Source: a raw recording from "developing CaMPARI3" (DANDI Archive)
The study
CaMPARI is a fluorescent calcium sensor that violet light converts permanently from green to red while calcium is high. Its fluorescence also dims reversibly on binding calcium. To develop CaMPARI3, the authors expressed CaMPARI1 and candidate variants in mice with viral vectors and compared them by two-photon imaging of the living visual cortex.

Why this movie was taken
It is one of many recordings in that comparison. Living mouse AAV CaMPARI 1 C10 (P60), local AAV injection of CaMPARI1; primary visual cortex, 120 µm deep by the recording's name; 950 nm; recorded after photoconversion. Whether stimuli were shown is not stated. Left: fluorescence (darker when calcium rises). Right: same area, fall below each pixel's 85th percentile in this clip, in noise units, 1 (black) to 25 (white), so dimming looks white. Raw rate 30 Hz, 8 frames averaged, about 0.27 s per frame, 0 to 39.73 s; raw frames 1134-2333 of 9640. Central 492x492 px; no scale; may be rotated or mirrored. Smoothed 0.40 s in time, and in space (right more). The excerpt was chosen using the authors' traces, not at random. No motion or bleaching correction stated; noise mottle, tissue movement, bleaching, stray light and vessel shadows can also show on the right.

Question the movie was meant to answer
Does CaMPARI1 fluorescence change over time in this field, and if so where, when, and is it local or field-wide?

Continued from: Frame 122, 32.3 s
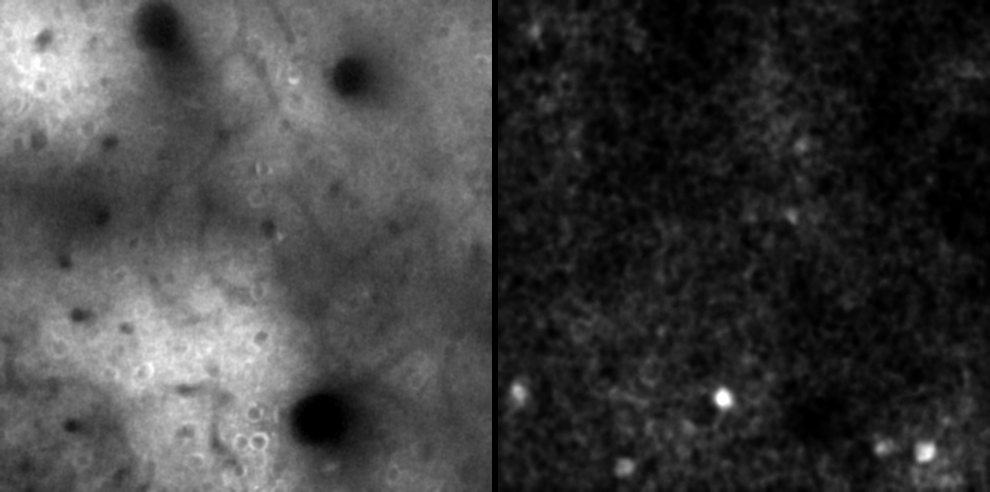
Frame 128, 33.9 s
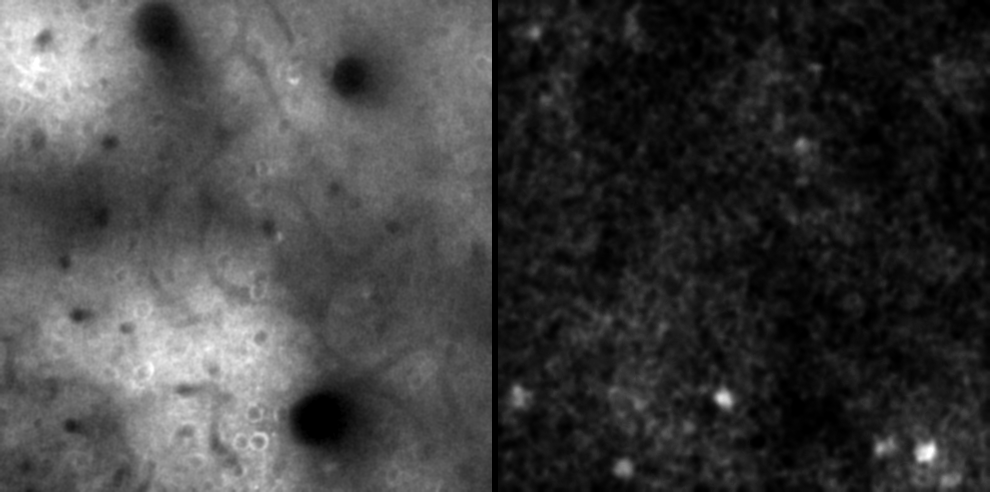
The cell beside the capillary has begun to recover while its neighbours stay active, so the cells in the lower tissue are not switching off together. Its CaMPARI1 fluorescence rises slowly from just after 32 s, and its dimming leaves the top of the scale by about 33.6 s but is still clear at 33.9 s, suggesting that spiking has slowed or stopped and clearance now exceeds entry. This return is slower than that of the neuron beside the largest vessel, so some spiking may continue.

Beyond the largest vessel, the strongest spot stays near the top of the scale, its neighbour broadens slightly, and a weak third spot becomes clearer, probably sustained firing in a small local group. The lower bright-tissue cell holds, while the outer-margin cell weakens slightly. In the upper field, the weak cell-sized spot above the mid-field neuron also holds.

Neuropil dimming stays on a plateau across the field, with a slight local gain in part of the lower bright tissue. A sustained rather than brief shared input would fit; an illumination change is not excluded.

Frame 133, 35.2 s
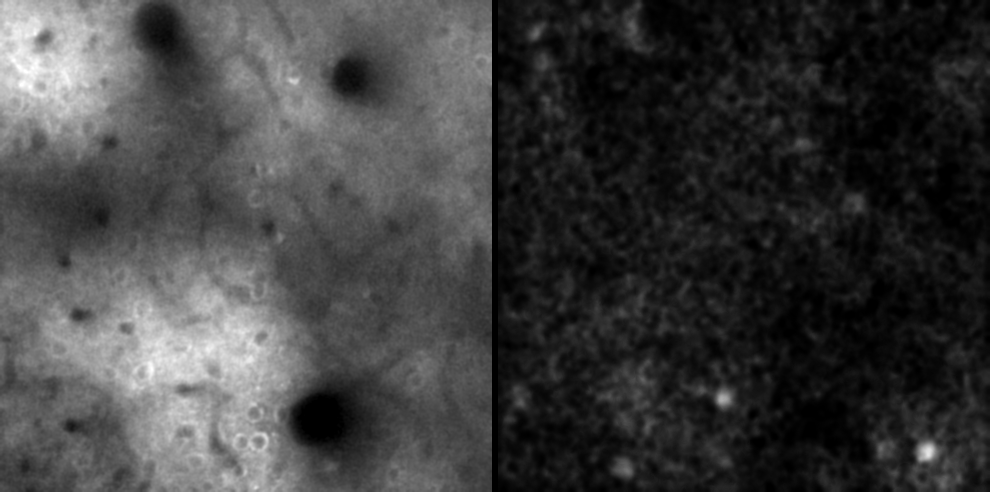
Most of the co-active cells in the lower tissue are now recovering, though at different rates, so spiking has probably slowed or stopped in each and calcium clearance is ahead of entry. CaMPARI1 dimming in the cell beside the capillary declines gradually but remains clear at 35.2 s. The outer-margin cell fades to a trace, and the one in the lower bright tissue becomes weak. Beyond the largest vessel, the two weaker spots sink toward background while the strongest dims only slightly, so that cell probably kept firing longer or carried a larger calcium load. Staggered recovery fits separate spike trains better than a common switch-off.

In the upper field, one weak cell-sized spot fades as another appears nearby at about 34.4 s and persists, possibly a new cell responding. A faint patch strengthening along an upper vessel could be vessel-edge movement.

Faint neuropil dimming persists in the lower bright tissue as its cells recover, so it does not simply follow their firing; local synaptic activity or focus drift remains possible.

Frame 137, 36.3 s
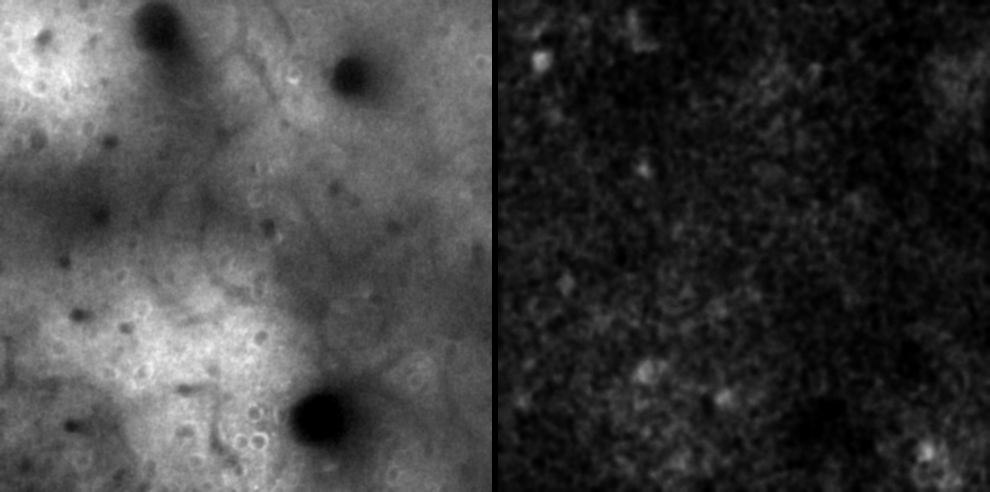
Activity is moving to other cells, some of them earlier responders, as the group in the lower tissue finishes clearing calcium. CaMPARI1 dimming in the cell beside the capillary weakens steadily but is still visible at 36.3 s, while the lower bright-tissue cell fades toward background. The strongest cell beyond the largest vessel now falls clearly too, so its firing has probably slowed or stopped. A faint ring beside it, visible from 35.7 s, may be a neighbouring cell starting.

In the lower bright tissue, a faint arc within the dimmed neuropil becomes a clear, partly ring-shaped patch by 35.7 s and strengthens to 36.3 s, probably a cell body with a sensor-poor nucleus beginning to fire. Some of the haze there may therefore have come from this cell or its processes. The cell beside the small dark disc in the upper bright region rises by 35.7 s and then holds. It is the same cell that dimmed near 13 and 24.5 s, and the change is again a pure fall in brightness, so a third spike train is more likely than vessel movement. A smaller mid-field spot that emerges from about 36.0 s lies on a cell already active from 13 to 17 s. Neuropil elsewhere changes little, so these onsets are local.

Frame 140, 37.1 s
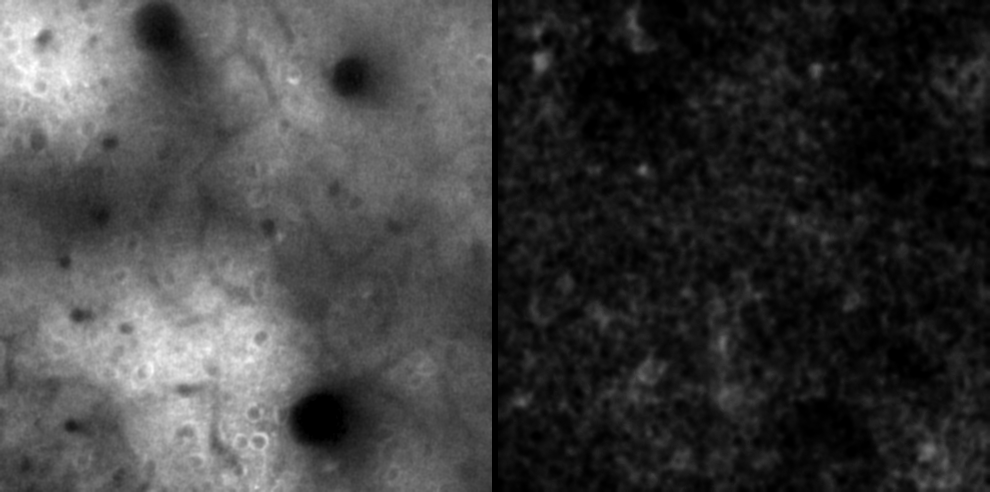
Most of the active cells are now clearing calcium, while a new elongated response builds in the lower bright tissue. The strongest cell beyond the largest vessel and its possible neighbour both fade. CaMPARI1 dimming in the partly ring-shaped cell also weakens after 36.5 s, so its firing was probably brief. The cell beside the small dark disc in the upper bright region and the mid-field cell decline too.

The compact spot of the cell beside the capillary becomes a weaker, broader patch. From 36.8 s, a faint streak appears from near it across the bright tissue, with a brighter segment strengthening by 37.1 s. The segment lies where a small spot dimmed near 16 and 28 s, so it is probably a separate small cell or process active again rather than calcium spreading from the recovering cell. The streak is roughly in line with a nearby capillary, so a slight vessel shift could add to it.

The patch along the upper vessel persists and stays edge-shaped, favouring vessel movement; the tissue there has shifted slightly. Neuropil begins to recover across the field from about 36.5 s, ending a plateau of some four to five seconds, so recovery is now shared as well as cell by cell.

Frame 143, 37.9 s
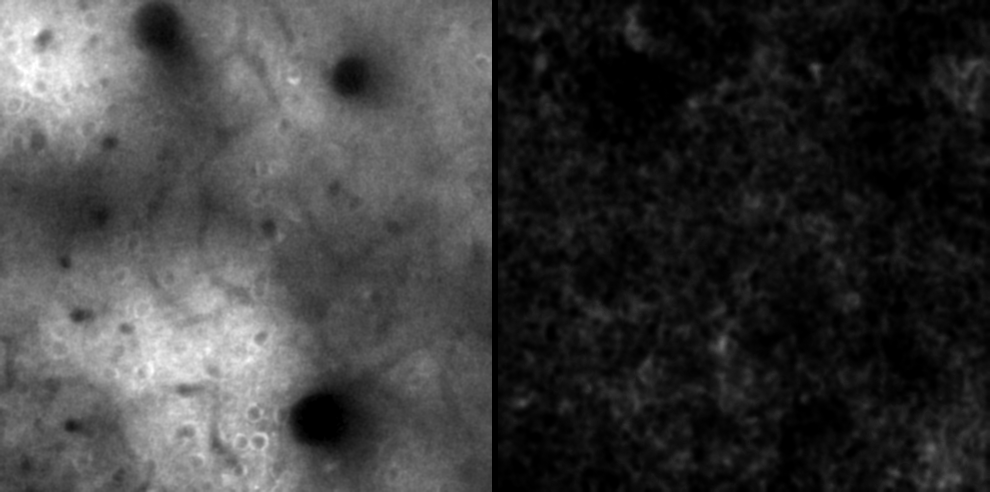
The field is recovering, with no strong new cell starting. CaMPARI1 dimming in the partly ring-shaped cell of the lower bright tissue shrinks to a trace by 37.9 s, and the broad patch left by the cell beside the capillary sinks close to the surrounding haze. The cell beside the small dark disc in the upper bright region fades and the mid-field cell is lost by 37.6 s, so clearance is ahead of calcium entry in all of these. Neuropil brightens with them, regaining nearly 1% of field brightness in this interval, though the field is still about 5% below its starting level.

The elongated response takes a different course: its bright segment holds as a compact spot through 37.9 s while the streak around it weakens. Its persistence as the older cell recovers, at a site that has dimmed twice before, favours a separate small cell or process with calcium of its own over a capillary shift.

Beyond the largest vessel, the last strong response breaks up into diffuse, weak dimming. A faint neuropil patch near the upper field margin stands out as the rest recovers; local synaptic activity, drift or bleaching could explain it.

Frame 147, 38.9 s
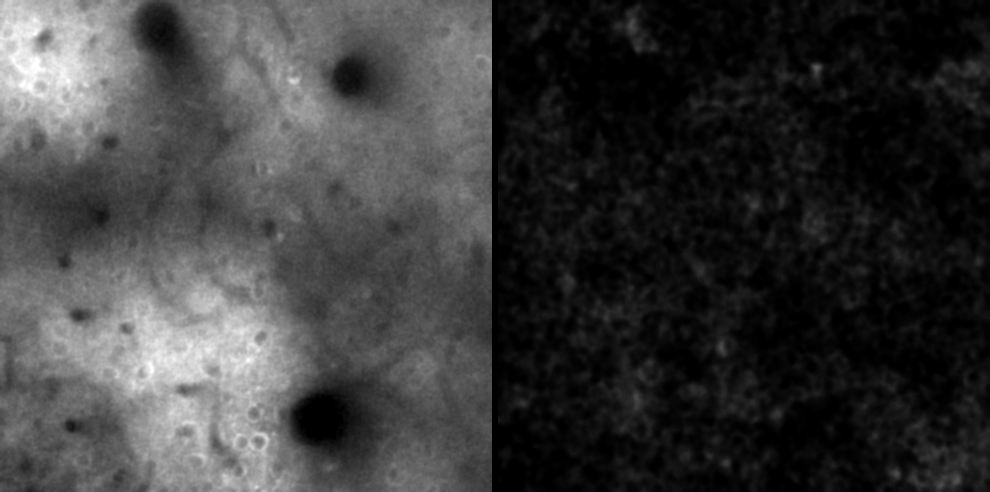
The last compact response is now clearing and the neuropil keeps recovering, with no convincing new cell starting. In the lower bright tissue, CaMPARI1 dimming in the small spot left from the elongated response holds to about 38.4 s, then weakens by 38.9 s. Such a gradual, reversible decline fits calcium clearance and sensor unbinding in a small cell or process.

Beyond the largest vessel, the formerly strong cell can hardly be picked out from the diffuse dimming around it. The neuropil patch near the upper margin also weakens slightly, so bleaching alone is unlikely there. The small marks at the edges of the upper vessel and small dark disc persist, which favours vessel movement over firing.

Most tissue is still measurably below its own bright level this late in the clip: the field as a whole is between 4 and 5% dimmer than at the start, most of all beyond the largest vessel. Because it is still brightening, part of this is reversible and may be lingering calcium in neuropil, but bleaching across the clip cannot be called small from this movie.

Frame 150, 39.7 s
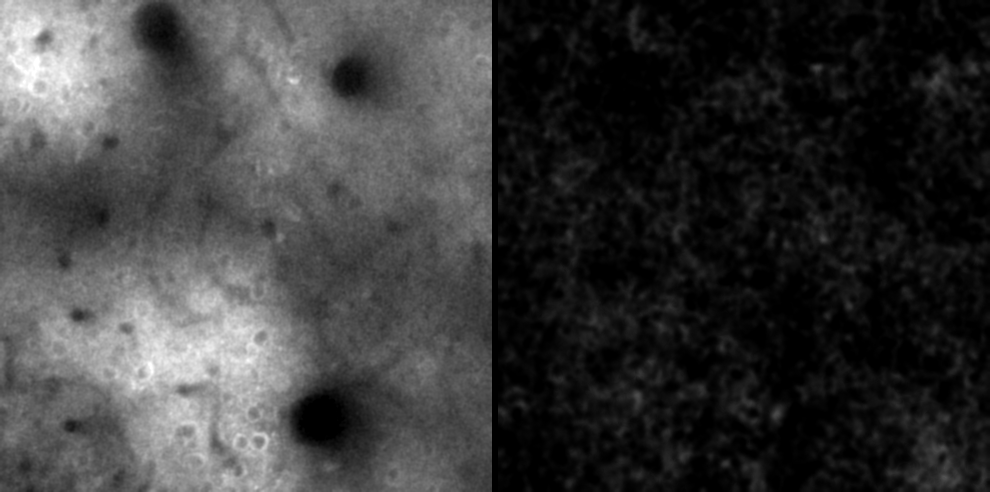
The cortex ends the clip with no convincing new firing but before the neuropil has fully recovered. In the lower bright tissue, the last compact spot of CaMPARI1 dimming fades almost into the haze by 39.5 s, so the small cell or process there has nearly finished clearing its calcium. Beyond the largest vessel, the diffuse dimming also weakens slightly, which argues against bleaching alone. The field is still brightening, yet remains more than 4% dimmer than at the start, a remainder that could be bleaching, unfinished recovery or both.

A faint spot at the rim of the largest vessel persists from 39.2 s, and a very weak ring lies over a neighbouring probable cell body. The spot fits slight vessel-edge movement; the ring could be a minor calcium rise, but is barely above the mottle.

Across the clip, the sharpest changes were local, reversible dimmings of single cells, lasting about one to several seconds, often repeated in the same cell, and best explained by separate spike trains. The neuropil dimming was shallower but field-wide, deepening near 9, 14, 22 and 32 to 36 s and recovering only partly each time. Shared synaptic activity fits it best, although this movie alone cannot exclude an illumination change.

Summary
Spikes let calcium into neurons; it binds CaMPARI1 and reversibly dims the green form, and brightness returns as pumps and exchangers clear calcium and the sensor releases it. This patch of living visual cortex starts quiet. A probable cell body dims briefly near 2.7 s and another from 6.9 to 11.5 s. The neuron beside the largest vessel then loses nearly 30% of its fluorescence (peak 18.4 s), recovers by 21.9 s and repeats about two-thirds as deeply at 27.5 s, best explained by two intense spike bursts. From 30.4 s several probable cells in the lower tissue become active together, peak between about 32 and 35 s and recover at different rates by about 38 s. Several sites respond more than once: the first responder again at 25 to 29 s, the mid-field neuron from 28 s, and a cell in the upper bright region at 13, 24.5 and 36 s. The whole neuropil also dims by a few per cent in waves, deepest from 32 to 36 s, and has only partly recovered by 39.7 s.

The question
Yes: CaMPARI1 fluorescence changes over time, on two scales. The strongest dimmings are cell-sized and local: beside the largest vessel (18.4 and 27.5 s), beside the nearby capillary (30.9 to 35.2 s) and beyond the largest vessel (31.5 to 36 s). Their recovery excludes bleaching as their cause, and unmarked neighbours and one-signed falls argue against movement. Calcium rises are the best explanation, although spikes were not recorded.

There is also a field-wide change. All parts of the field fall together near 9, 14, 22 and 32 to 36 s, to about 4, 4, 5 and 6 to 7% below the start, and recover incompletely, ending more than 4% down; bleaching may explain part of that remainder. The fractional fall is unrelated to local brightness, which excludes a simple additive light leak, and fine detail is neither displaced nor clearly blurred. A proportional illumination or blood-absorption change is not excluded. Three of the waves begin about 12 s apart (6.5, 18 and 30 s). Five other recordings in this dataset dip with a similar period and at a similar time counted from the start of recording, including one made during visual stimulation. Published CaMPARI recordings of mouse visual cortex used 4 s of drifting grating followed by 4 or 8 s of gray (PMC9871923). A stimulus cycle is therefore a likely driver, but the file does not state one, the 14 s wave lies off that cycle, and the chosen excerpt may overstate typical activity.

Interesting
1. One neuron beside the largest vessel burst twice, about nine seconds apart, while adjacent rings stayed unmarked; a cell across the vessel dimmed weakly both times. Neither burst followed the 12 s rhythm closely, so it may reflect internal drive or distinct tuning, or its neighbours may report calcium poorly. Confidence: high for recurrence, low for cause. Test: repeat visual stimuli during imaging with targeted spike recording.

2. Cells in the lower tissue became active within about a second of each other (30.4 to 31.5 s), just as the neuropil began its third timed wave, but recovered separately. Shared input, perhaps a stimulus they prefer, could start them, with spiking or calcium handling setting each ending. Confidence: moderate for shared drive, low for an ensemble. Test: look for repeated co-activation in the full recording against time-shifted traces, with the stimulus log.

3. Neuropil dimming did not simply follow nearby cell bodies: it was near a minimum when the strongest neuron burst at 17 to 18 s, and stayed deep near 35 s as cells recovered. It could report incoming axons or dendritic input; in other two-photon work on layer 2/3 of mouse visual cortex, neuropil responses to gratings were more reliable than those of neighbouring cell bodies and fluctuations were coherent over at least 200 µm (PMC5519560). Confidence: moderate. Test: align all recordings to the stimulus log, with a calcium-insensitive reference fluorophore.

